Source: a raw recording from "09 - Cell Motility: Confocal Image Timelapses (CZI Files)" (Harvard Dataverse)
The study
Live cells with a constitutive red reporter were imaged hourly in hydrogels (3D culture inferred) to track motility. Conditions were Control, Stiff and CondMed (inferred: untreated, gel stiffening, conditioned medium), each with three gels and three fields per gel, in four sessions. Species, cell type, gel composition, treatment timing and dose, and the meaning of hour 0 are not stated.

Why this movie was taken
It is one of this collection, CondMed gel 2, field 1, last session (labelled 65-74 h; file clocks suggest up to 1 h earlier). Ten frames, 1 h apart, span 9 h. Both panels show one 639 µm field (1.07 µm/pixel, 10x/0.30). Left, grey: red reporter, maximum projection of 27 confocal planes (nominal step 5.67 µm), so depth is lost. Right: the same signal in red over brightfield (middle plane only), used by the authors to track gel drift. Drift in xy and focus is uncorrected: whole-field motion is not migration, and cells can brighten or fade by entering or leaving the imaged depth. The brightest parts saturate. Objects without red may lie outside the imaged depth. Large round outlines are unidentified.

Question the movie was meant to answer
Do individual cells move or change shape over these hours, relative to any motion of the gel itself?

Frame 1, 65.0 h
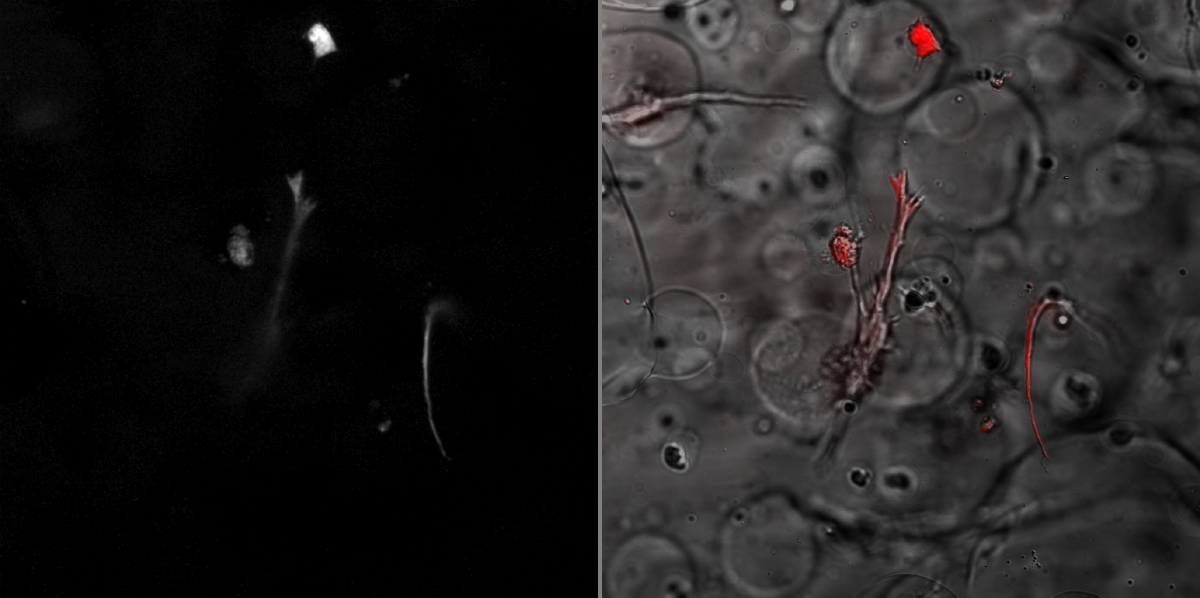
Cells that continuously make a fluorescent reporter are living inside a hydrogel, probably in 3D, in conditioned medium whose secreted factors may alter their behaviour. In other 3D cultures, elongated cells move by extending actin-driven protrusions, gripping the matrix through adhesions and pulling the body forward with actomyosin. Dense gel can block them unless they degrade it, deform it or find gaps. The hourly frames will test whether these cells advance or reshape independently of the gel, with the unidentified round outlines as possible landmarks for drift.

At 65 h the population is mixed. The central cell, or bundle of overlapping cells, is strongly polarised: a process runs from a granular base and splits into finger-like branches, as expected of a tip exploring the matrix. A second, thinner strand leaves the same base and passes a lumpy, two-lobed granular body, which has a dimmer cap set off by a cleft. That body could be a swelling on the strand, or a rounded, retracting or dying cell against it. Beyond the central cell, another forms a slender, bowed process more than 150 µm long, perhaps following a curved surface. A very bright compact cell near the top has only a short tail. An elongated cell at upper left has little reporter signal, perhaps because it lies outside the imaged depth. These shapes record past spreading; one frame cannot show whether any cell is moving now.

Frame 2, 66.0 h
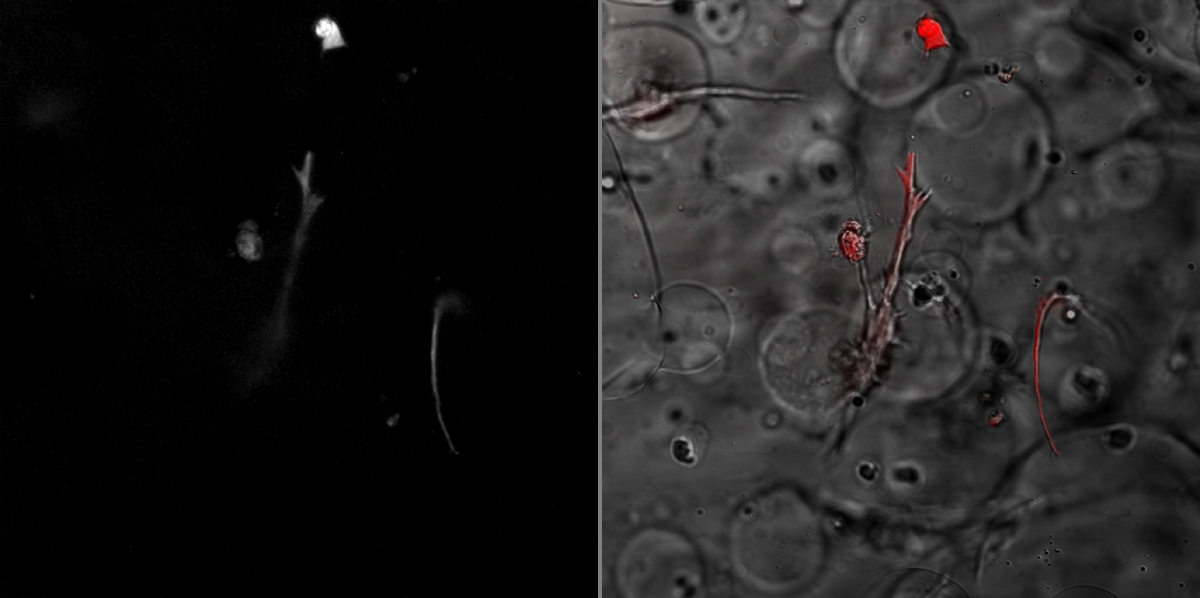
The central cell is extending its protrusion from one branch of the tip. The gel has shifted by roughly 10 µm, carrying most round outlines and particles with it. Beyond that shift, the farthest finger has grown about 15 µm, halving its distance to a small particle ahead. The neighbouring finger shifts only a few micrometres and the shaft holds position relative to the gel, so the cell is pushing out one finger rather than sliding forward. Probably actin assembly drives this finger while its neighbours stay anchored or slow; neither actin nor adhesions are labelled. The granular base has not followed, so this is protrusion without demonstrated migration.

The bowed process and the granular compact body travel with the gel, and the body gives no sign of active rounding or breakdown this hour. The upper-left cell's long process now ends about 10 µm shorter relative to the gel, which could be retraction or its tip leaving the single brightfield plane. Not everything is held: in the largest rounded space, beyond the bowed process, a dark round body without reporter moves about 12 µm relative to the gel and a cluster of small particles rearranges. The space may therefore hold fluid, with loose material floating in it.

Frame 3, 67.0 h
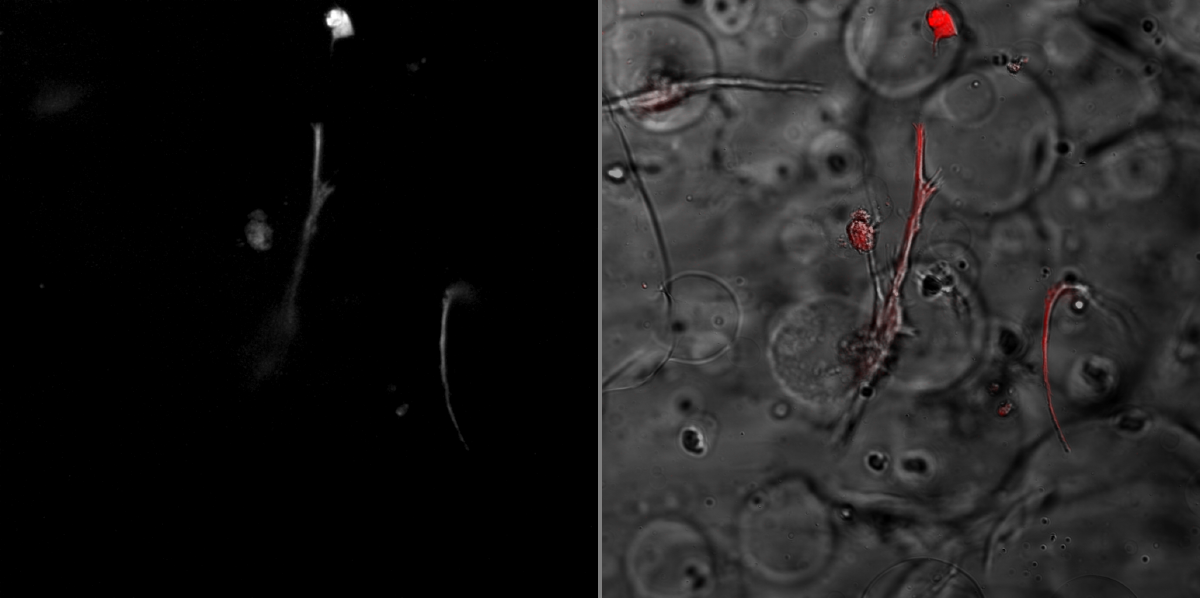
The central cell keeps growing its leading process, while its rear still stays put. The gel has drifted about another 14 µm; beyond that, the leading tip has advanced roughly 20 µm, at least as far as the previous hour. It has reached the spot where the small particle lay ahead of it. The side finger on the left of the tip is no longer distinct, leaving a longer, straighter main process with a tiny fork at its end. Probably one branch has won out, with the other retracted or absorbed. Fine spikes now show beside the lower shaft, perhaps new filopodia or fibres entering focus. The granular base moves only with the gel, so the cell is elongating rather than migrating.

The upper-left process has regained about 10 µm, so its earlier shortening was either temporary retraction or a focus change. The two compact bodies move with the gel. The bowed process may have lengthened slightly at its lower end, but only by a few micrometres.

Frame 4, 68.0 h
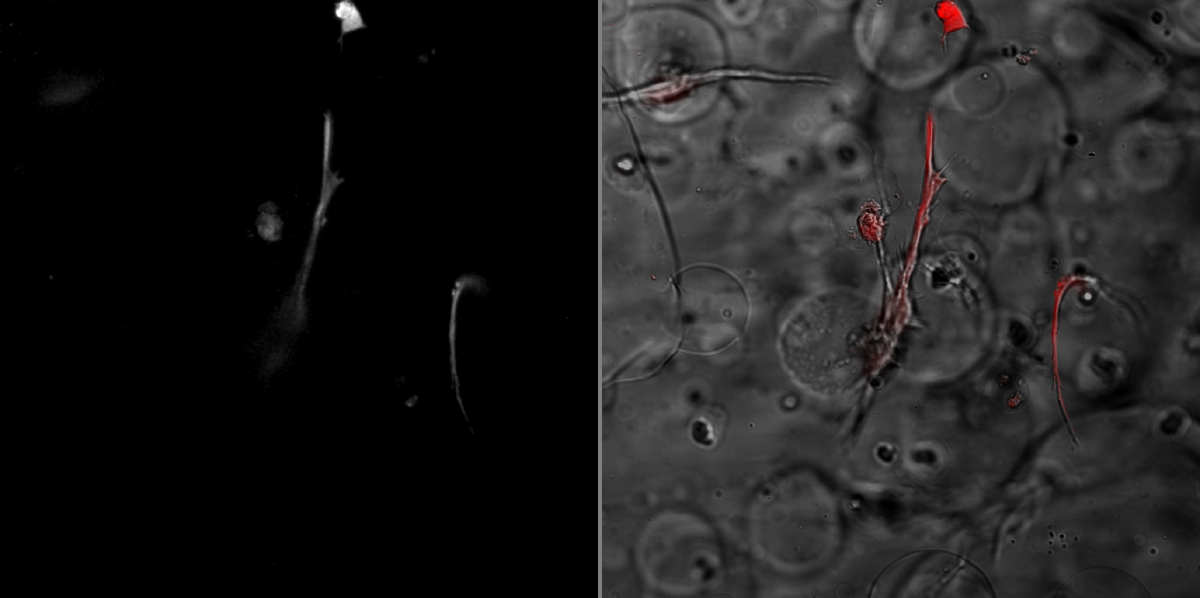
The central cell has almost stopped growing its main process this hour, while a side probe keeps extending. The gel drifted about 13 µm and the leading tip travelled with it, gaining only about 3-5 µm after about 15 and 20 µm in the previous two hours. The base also holds its place in the gel. The cell keeps its new length, so this is a pause rather than a retraction; the tip may have met denser gel, or actin assembly may have slowed while adhesions mature. On the side branch a fine spike reaches about 10 µm farther and has become thinner, as expected of a filopodium, and the hair-like spikes beside the lower shaft persist.

The bowed cell's continuous reporter signal now ends 10-20 µm short of its previous lower limit, leaving one faint bead beyond a gap, although its brightfield outline still continues. Cytoplasm may be withdrawing from the thin end, or that signal may simply have dimmed with focus. The upper-left process and the granular compact body move with the gel.

The dark round body in the largest rounded space jumps about 35 µm relative to the gel, farther than any process grew. It carries no reporter, so it could be a loose, rounded cell or debris; passive floating is at least as likely as migration.

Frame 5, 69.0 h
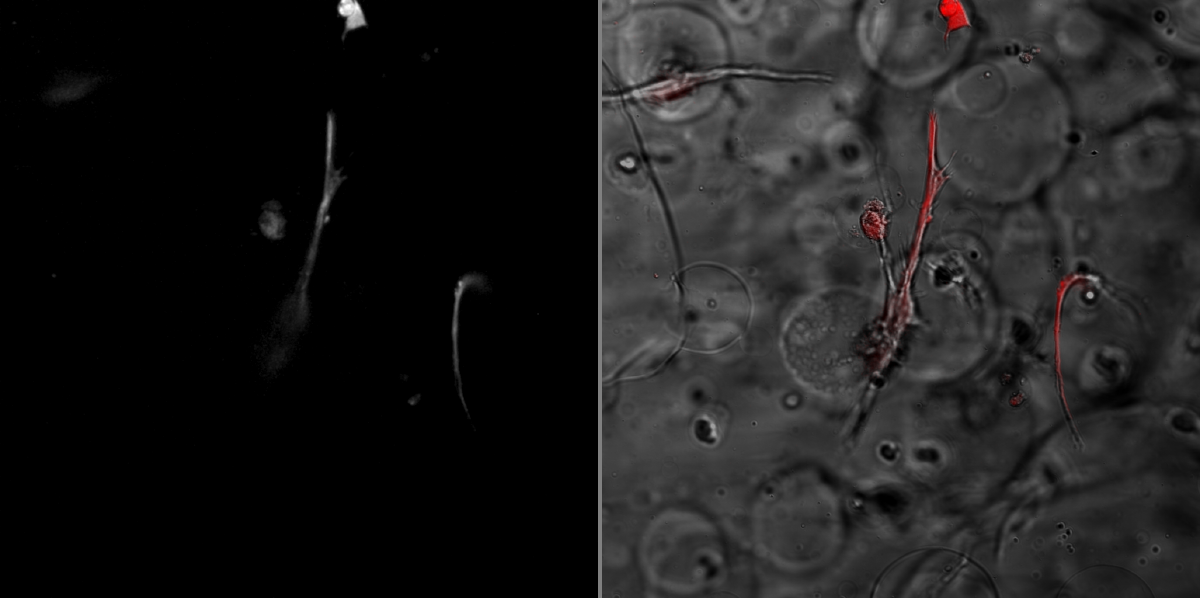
The central cell stays paused for a second hour, holding its full length without growing or clearly retracting. The gel drifted only about 3 µm this time, so the stillness is easier to trust: the leading tip, granular base and tail behind it all travel with nearby particles. After roughly 35 µm of growth in two hours, the process is probably held by adhesions that resist recoil, but without enough pull to bring the base forward. The long spike on the side branch also keeps its reach, so this probe has lasted more than one frame. Spikes beside the base have changed by a few micrometres at most, through probing or focus differences.

The bowed cell's reporter-filled part shortens little further, which argues against steady withdrawal. The granular compact body also holds still, with its dimmer cap and cleft unchanged, and the strand beneath it still runs to the base of the central cell. The strand is probably a second cellular process, though overlap could mimic the connection.

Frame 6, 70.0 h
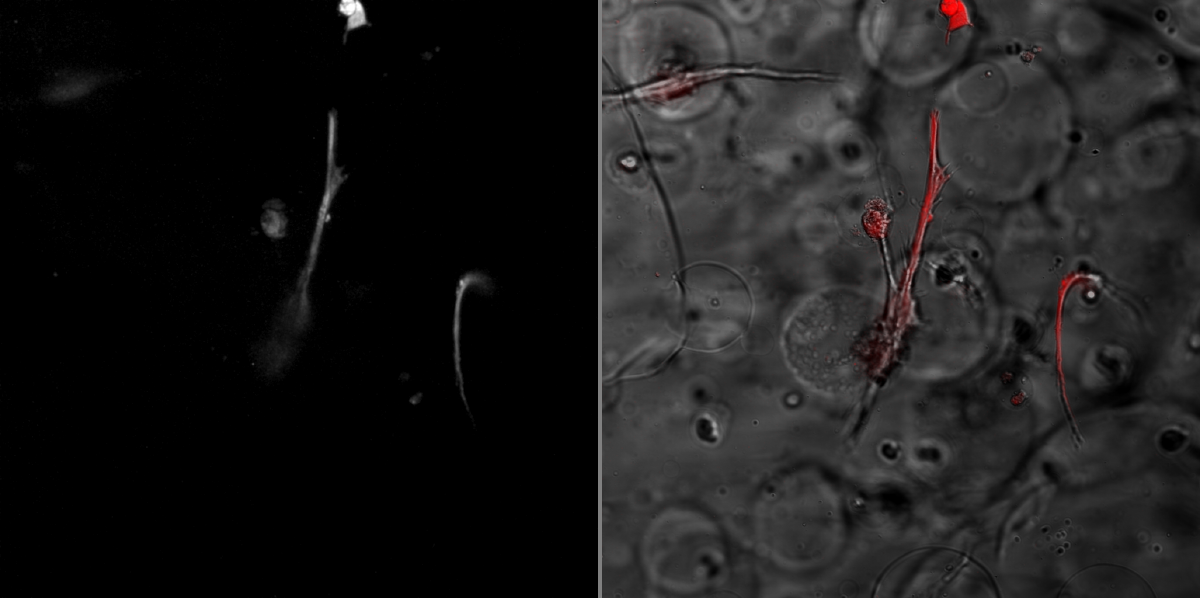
The central cell holds its main process for a third hour while its side branch exchanges one probe for another. The long spike kept at 69 h now ends about 15 µm shorter, and a second, fainter spike points outward from the branch corner. Filopodia that find no lasting grip are commonly pulled back and replaced; focus could hide part of a spike, but the reporter speck near the old spike's end is gone too. The gel drifted only 1-2 µm, and the leading tip, the knob on the shaft and the base all moved with it, leaving no more than 1-2 µm of possible growth. Holding the new process without recoil fits stable adhesion along its length, though adhesions are unlabelled.

The granular compact body keeps its size, position, dimmer cap and cleft, so it may be two lobes, a cell with a large stable bulge or cell fragments. The base, upper-left cell and several scattered specks all look brighter together, which points to imaging rather than increased reporter production. The bowed cell and the upper-left process show no clear change. In the largest rounded space the dark round body shifts about 27 µm in a new direction, which suits floating better than directed migration.

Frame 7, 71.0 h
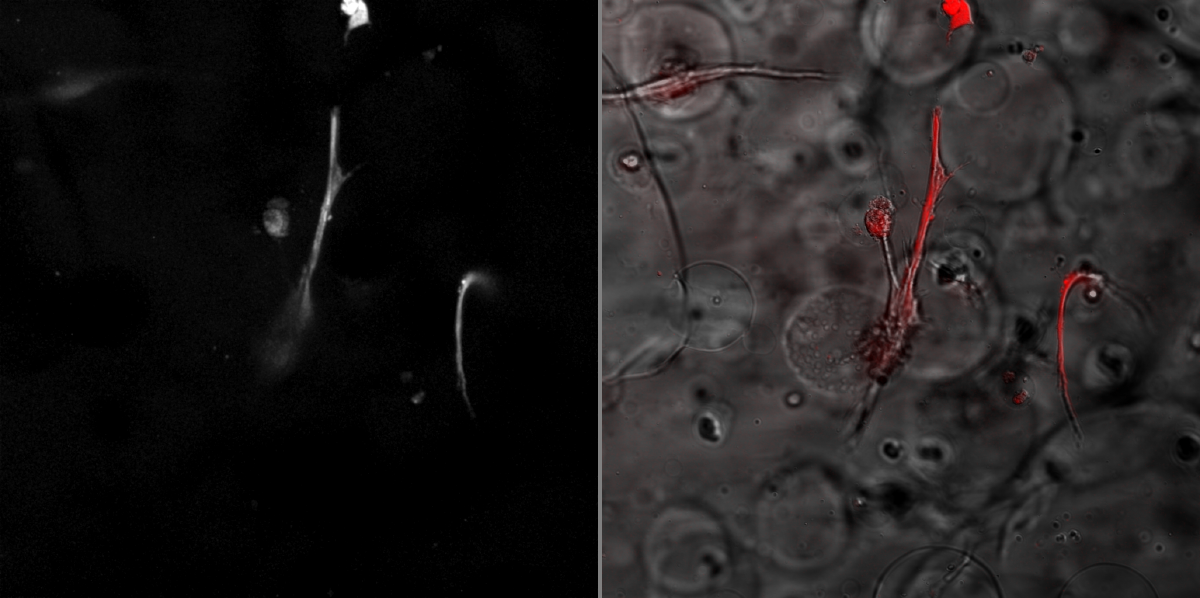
The central cell holds its leading process for a fourth hour. The gel drifted only about 2 µm, and tip, shaft and granular base moved with it, so the cell neither advances nor recoils. Its side branch is the exception: the fine spike from its corner now reaches about 12 µm farther out, while the older, longer spike beside it is no longer distinct. This fits filopodial turnover on an otherwise anchored cell. The whole field, background included, is brighter, as it also becomes in control gels of this session, so faint structures are easier to see; but the spike is longer in brightfield as well.

That brightening also shows weak reporter signal beneath the granular compact body, pointing toward the base. This strengthens the case that the joining strand is cellular, but does not prove both belong to one cell. The body itself keeps its two lobes.

The bowed cell's lower end lies about 5-7 µm shorter relative to the gel. The upper-left process also ends slightly shorter in brightfield. Both could be small retractions, but similar shortening of the upper-left process reversed earlier, so a focus change remains possible.

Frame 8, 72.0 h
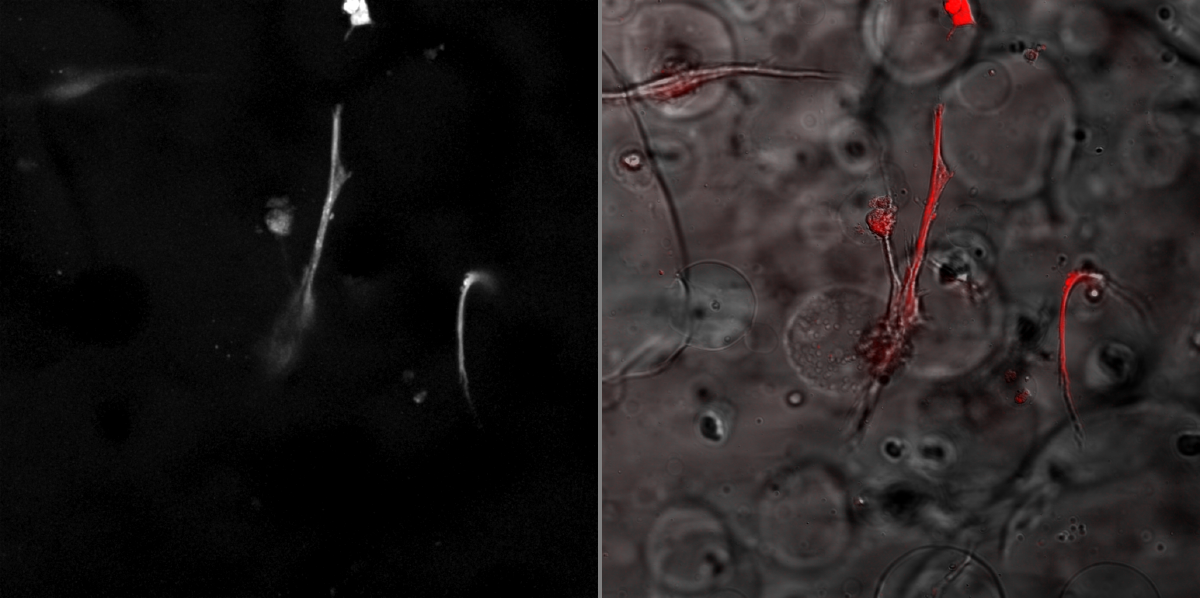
The central cell withdraws a side probe while holding its main process for a fifth hour. The fine spike on the side branch, about 25 µm long an hour ago, is gone in both views, leaving a blunt, slightly broader web. Fluorescence background is no dimmer, so retraction is more likely than fading; the spike probably found no lasting grip and its actin core was dismantled. The gel drifted about 2 µm, and the tip gained at most 2 µm beyond that. The base stayed put, so there is still no migration.

The upper-left cell shows a short side projection, now roughly 15 µm from its long process and several micrometres longer than an hour ago. It may be a new branch, or one entering the focal plane.

The granular compact body keeps its cap and cleft. The notch looks sharper in brightfield as one side of the cap thins, but the reporter-filled cap is no narrower at its neck, so this need not be constriction. A faint reporter strand toward the base further supports a cellular link.

The bowed cell's brightfield outline regains roughly 7 µm, so its previous shortening was not lasting retraction and may have been focus; its brighter reporter signal reaches no farther.

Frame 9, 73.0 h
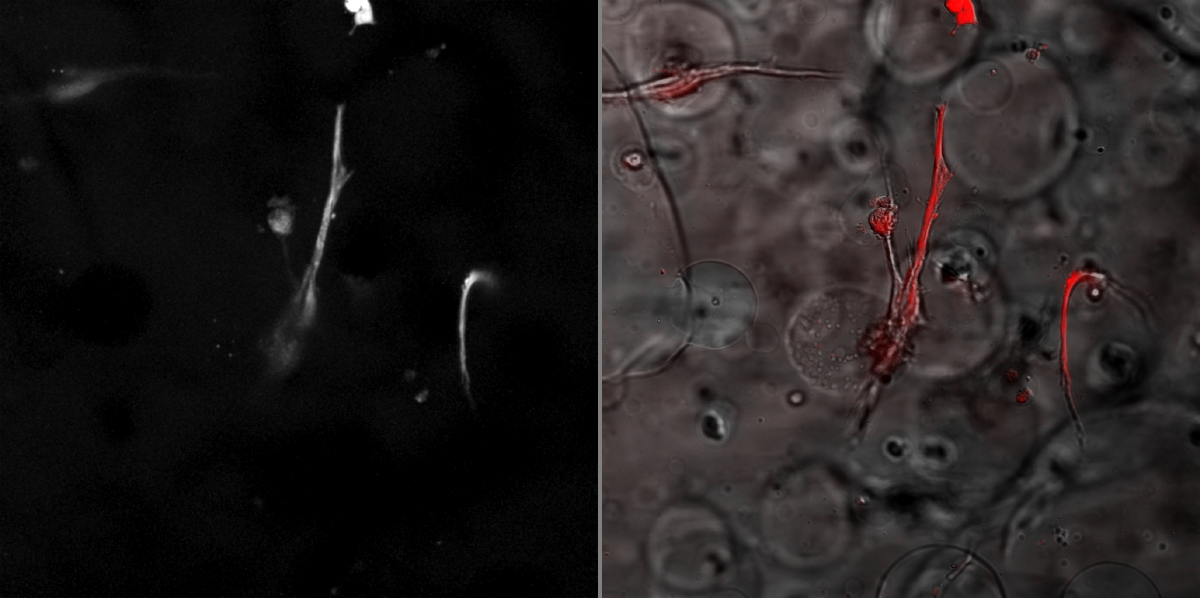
The central cell holds its leading process for a sixth hour, neither advancing nor recoiling. The gel drifted only about 1-2 µm, and the tip, shaft and base moved with it. The side branch keeps its blunt web: its corner carries only bristles a few micrometres long, with no regrowth of the lost 25 µm spike. That supports real withdrawal, leaving an anchored process that now probes only locally.

The granular compact body keeps its size and its cap, as it has since 65 h, and neither lobe has separated. That argues against a short-lived bleb, while two touching bodies or very slow fragmentation remain possible. Reporter signal along the strand to the base is easier to follow, and the strand continues past the cap, as it did in fainter form from the start. The body may therefore be a swelling on a longer second process, or a rounded cell sitting on one.

The upper-left cell keeps its short side projection. The bowed cell's body and brightfield outline hold position, but its reporter signal ends roughly 5-8 µm higher. With the outline still there, focus or a thinning of cytoplasm explains this better than retraction of the whole tip.

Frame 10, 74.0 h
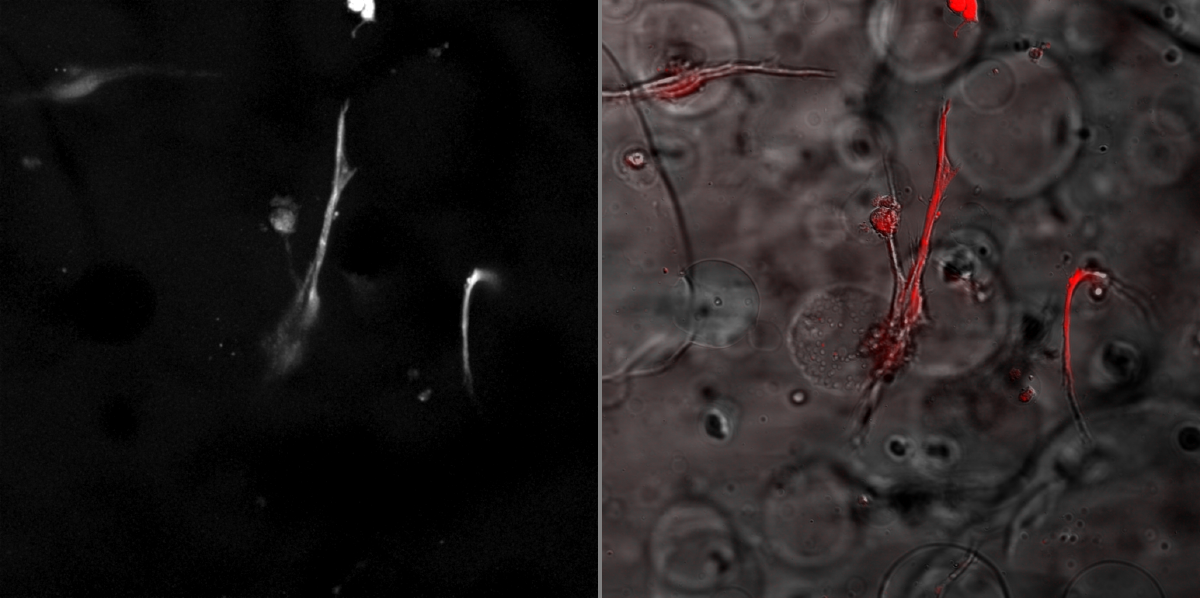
The central cell shows slight renewed activity at its leading tip after several hours of holding. The gel drifted about 3 µm; beyond that, the blunt, forked end has drawn out into a narrower finger roughly 4 µm farther on. Actin assembly may be restarting in one prong, but this is close to the measurement limit and could be a small tilt or focus change. Short bristles also stand out on the shaft below the side web, which itself has barely advanced. These fit local filopodial probing by a process that otherwise stays anchored.

The very bright cell, cut by the edge of the field, reshapes: its lower lobe narrows by about 5 µm and the cleft beside it deepens while its short tail remains, probably a local retraction. The granular compact body keeps its cap, with no separation, so rapid fragmentation looks unlikely. The bowed cell's reporter end recedes by about 7 µm more, but its brightfield outline remains. The upper-left cell changes only within focus uncertainty.

Over nine hours, the central cell reshaped without migrating: its process gained about 45 µm, mostly early, while its base stayed within about 2 µm of its place in the gel. This field alone cannot link that behaviour to conditioned medium.

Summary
Cells carrying a constitutive reporter sit in a hydrogel, extending long processes while their bodies stay put. In other 3D cultures, actin assembly pushes such processes out, adhesions hold them, and myosin II pulls the body forward (PMC10605924). The central cell showed only the first two steps, as far as shape can tell. Between 65 and 67 h one branch of its tip grew about 35 µm beyond gel drift while its neighbour disappeared. From 68 to 73 h the process kept its length without recoil, creeping by a few micrometres at most, probably anchored. Meanwhile the side branch turned over its probes: one spike lengthened by 68 h and shortened by 70 h, and another reached about 25 µm at 71 h and was gone at 72 h. By 74 h the tip had perhaps gained another 4 µm, bringing the total to about 45 µm. The granular base never followed. The granular compact body kept its dimmer cap and cleft throughout and did not separate. The upper-left and bowed cells showed no lasting displacement. Drift was about 10-14 µm per hour until 68 h, then about 1-4 µm.

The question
Partly answered. One cell clearly changed shape independently of the gel: between 65 and 67 h the central tip outran the round outlines, compact body and bowed cell, which moved together. The 70, 72 and 74 h frames show the new length retained. No reporter-bearing cell body visibly migrated; the central base stayed within about 2 µm of the gel. A dark round body without reporter did move, by up to 35 µm in an hour, but in changing directions inside a rounded space where small particles also rearrange, so it is probably floating. Smaller shape changes were a side projection on the upper-left process from 70-72 h and a narrowing lobe on the very bright cell at 74 h. Slow movement of a few micrometres, or movement in depth, would be missed. The bowed cell's reporter end receded by about 35 µm from 67 to 74 h while its brightfield outline stayed; focus or thinning cytoplasm could explain this. The brightening after 70 h also occurs in control gels, so it is not more reporter. The brightest cell drifts partly out of view. One field cannot show an effect of conditioned medium.

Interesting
1. *Burst, then hold.* The central process grew 15-20 µm per hour for two hours, similar to long protrusions of cancer spheroids in collagen (about 21-25 µm per hour, PMC10605924), then kept its length with no body advance. Traction may be too weak, or the body may be physically trapped. I am confident of the sequence, not the cause. Image actin and adhesions with matrix beads, and test myosin or protease inhibition.

2. *Cells along round structures.* The bowed process curves beside an outline, and the central process runs between others. Control gels have similar outlines, so conditioned medium need not cause them. Some match dark areas in the fluorescence background at 72-74 h, and material moves freely inside the largest, so some may be fluid-filled spaces. Interfaces might guide cells, but projection overlap is possible; confidence is low to moderate. Label the gel and reconstruct contacts in 3D.

3. *A stalked compact body.* From 65 h a thin strand runs from the central base past the compact body and on for about 50 µm; reporter signal appears along its lower part from 71 h. The body could be a swelling on a second process, or a separate rounded cell. A cellular strand is likely; shared cytoplasm is uncertain. Test with membrane and nuclear labels, photobleaching for continuity, and a death marker.

